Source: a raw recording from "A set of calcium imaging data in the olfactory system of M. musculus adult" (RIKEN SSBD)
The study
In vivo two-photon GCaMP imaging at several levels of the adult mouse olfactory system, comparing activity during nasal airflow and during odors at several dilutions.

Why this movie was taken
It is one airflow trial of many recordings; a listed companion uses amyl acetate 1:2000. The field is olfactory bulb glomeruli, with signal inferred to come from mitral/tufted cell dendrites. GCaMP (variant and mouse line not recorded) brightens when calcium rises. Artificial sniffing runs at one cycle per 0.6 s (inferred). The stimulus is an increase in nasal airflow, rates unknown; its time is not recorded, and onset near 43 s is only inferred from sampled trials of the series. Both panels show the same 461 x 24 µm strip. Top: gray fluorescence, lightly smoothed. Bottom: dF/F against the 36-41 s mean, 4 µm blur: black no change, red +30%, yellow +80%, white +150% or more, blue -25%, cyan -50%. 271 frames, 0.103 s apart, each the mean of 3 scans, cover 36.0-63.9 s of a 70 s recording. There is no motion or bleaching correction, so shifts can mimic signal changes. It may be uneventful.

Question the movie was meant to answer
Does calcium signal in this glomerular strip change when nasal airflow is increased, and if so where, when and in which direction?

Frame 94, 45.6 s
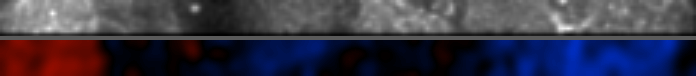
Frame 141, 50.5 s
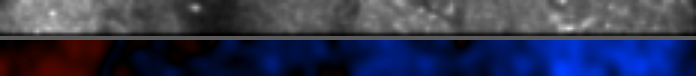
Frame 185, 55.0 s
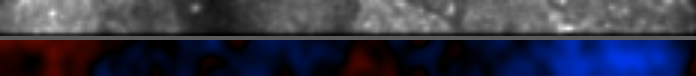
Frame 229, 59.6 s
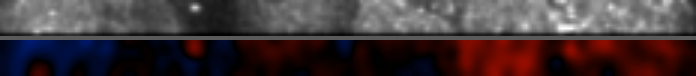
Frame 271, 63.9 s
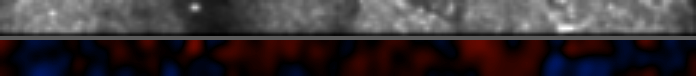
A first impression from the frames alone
Sharply bordered glomerulus with a long-lasting off response. This tissue sat at or slightly below baseline while the end glomerulus was driven. From about 56.2 s it climbs to 15-20% above baseline by 57.5 s, as the end glomerulus loses its drive, and it is still raised at 63.9 s. The rise fills one block with straight borders and persists through all sniff phases, so it looks like one glomerulus that responds to the end of strong airflow. Its preceding suppression was only about 5-8%, shallower than its neighbour's fall of about a fifth, yet its later rise is larger and more sustained. Rebound in proportion to suppression therefore does not explain it. Inferred alternatives are off-responding sensory input, release from a specific lateral inhibitor, or residual odor arriving as flow falls.

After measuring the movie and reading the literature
One smell-relay unit brightens when airflow drops
In one recording from a mouse's smell centre, one sharply bordered patch, probably a single glomerulus, dimmed slightly while nasal airflow appeared to be raised, then brightened by about a fifth within a second or two of its apparent end and stayed bright for at least seven seconds.

What cannot be tested comes first: there is one airflow trial, no flow record, no calcium-insensitive channel and no afferent imaging. The stimulus end is inferred from the left glomerulus, and every statement on mechanism is inference.

Within those limits the signal is real. One of seven regions measured in the airflow trial, a block of neuropil about 55 um wide, sits 7-8% below baseline while the left-end glomerulus is driven. It then rises to about +22%, or +16% if display gamma is left in. The 2-s step at offset is 0.28; the same statistic stays within -0.04 to +0.05 in quiet periods. Its half-rise is at 56.5 s, about 0.4 s after the left glomerulus falls. It is still about +14% at the end of the excerpt. Its left border lies on a dark gap that does not change. Drift is at most 0.4 um, worth 0.3%, and averaging three scans cannot produce it. A local axial change is unlikely but not excluded. This behaves like one glomerulus.

The reader's account needs two adjustments. The block is raised in all sniff phases but keeps a small sniff rhythm, which disappears during the step and returns. And suppression matters within the block: pixels that dim more later brighten more (r = -0.67). That relation does not generalise: it is absent in the companion and not significant or of opposite sign in the other regions tested. Between regions overshoot is not proportional to suppression, as the reader said.

The companion odor trial (0 of 1 as a large repeat) is a different stimulus. The block shows only a small offset rise there (about +10%, outside its quiet range), while the mid glomerulus jumps to +24% with almost no prior dip. So plain rebound is insufficient. Loss of inhibition from the left glomerulus is also insufficient, because it falls further in the odor trial. Amyl acetate residue is unlikely because the block barely responds to that odor.

I favour suppression during high flow followed by release with overshoot (45%), over an afferent that is more active as flow falls (27%). Present data cannot separate them.

The source paper could not be read and may plot this trace. The nearest paper opened, PMC3578271, found off responses to odor offset in 2% of 91 responding glomerular regions. Occasional mitral off responses to odors and flow-dependent mitral/tufted spontaneous firing are also in print. I found no printed glomerular off response to an airflow step in ten searches of an incomplete library. What is left as new is one glomerulus in one trial: a clean example of a known kind, worth checking against the other airflow trials.

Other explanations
1. Sensory input that is itself inhibited by, or stronger after, high flow. For: abrupt, whole glomerulus, sustained, sniff-modulated; PMC8059884 reports that suppressive M/T calcium nearly always matches suppressed glutamate. Against: nothing decisive; no afferent imaging. 27%.

2. Release of lateral inhibition from the left glomerulus specifically. For: timing. Against: in the odor trial it falls further (to -20%) but the block rises at most about +10%. 8%.

3. Odor residue arriving as flow falls. Against: the block barely responds to amyl acetate (mean +1.9% at 42-56 s, largest 1-s mean before 54.9 s +5.6%), while the strongly driven right region (smoothed peak +165%) returns only to about baseline after the airflow step. Unknown contaminants remain. 6%.

4. Focus, drift or blood flow. Against: drift far too small; a pure gain of 1.21 fits the block with residual 0.059, similar to 0.056 during the step; similar drift in the companion without the signal. A local axial change cannot be excluded without a second channel. 4%.

5. Spontaneous event by coincidence. Against: no comparable step in 88 and 87 overlapping quiet starts in the same block. For: one airflow trial, a quiet record of only seconds. 6%.

Other, about 4%.

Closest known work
Nearest: PMC3578271 (opened). OFF responses to odor offset in mouse juxtaglomerular cells; of 91 responding glomerular regions 2% were OFF and 11% inhibited; stimulus duration was varied to prove offset locking. Same: glomerular off response. Left as new here: an apparent airflow step as the stimulus, long persistence and mitral/tufted origin (inferred), in one glomerulus and one trial.

PMC4219419 (opened): mitral cells occasionally show off responses to odors; none in almost 1000 external tufted cell-odor pairs. Differs: somata, odors.

PMC8127944 (opened): M/T glomeruli; response window extended 1 s because inhibition induces excitatory rebound in tufted cells, citing Cavarretta 2018. Differs: odor plumes, rebound assumed.

PMC3027679 (opened): deodorised flow rate changes M/T spontaneous firing and pattern in rat. Differs: steady flows, single units; no flow offset in the passages read.

PMC13116878 (opened): basal glomerular activity depends on airflow. Differs: nostril plugging, slow ratios.

PMC8059884 (opened): suppressed M/T calcium mirrors suppressed glutamate; cites Balu and Strowbridge 2007 on mitral rebound (reference only).

PMC6597857 (opened): clean-air inhalation suppresses some tufted cells. Differs: single inhalations.

PMC3610170 (opened): apparent offset responses can come from sniff bursts; here sniff rate is 1.66-1.68 Hz throughout.

PMC8982644 (search result only): hyperpolarisation lowers mitral spike threshold in rat slices.

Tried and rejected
- Lateral or vertical shift: measured and simulated; far too small.
- Global focus change: texture correlation with baseline 0.95 in the block, 0.93-0.98 in other glomerular regions.
- Averaging, projection or excerpting: each frame averages 3 scans (0.1 s), far shorter than the signal; no duplicate frames; the rise is seen with and without gamma inversion and in the lower panel. Light smoothing could soften but not create a 55 um block. The excerpt ends at 63.9 s, so the true duration is unknown; the chosen 36-41 s baseline sets the zero but not the 0.28 step.
- Bleaching: wrong sign, local.
- Spill-over: neighbours are at or below baseline as the block rises; gap tissue flat.
- Rebound strictly proportional to suppression: fails between regions.
- Left-glomerulus disinhibition as sufficient cause: fails in the companion.
- Sniff-rate change: none.
- First version said the block rose at most 2.4% to amyl acetate; that was a window mean. Corrected.

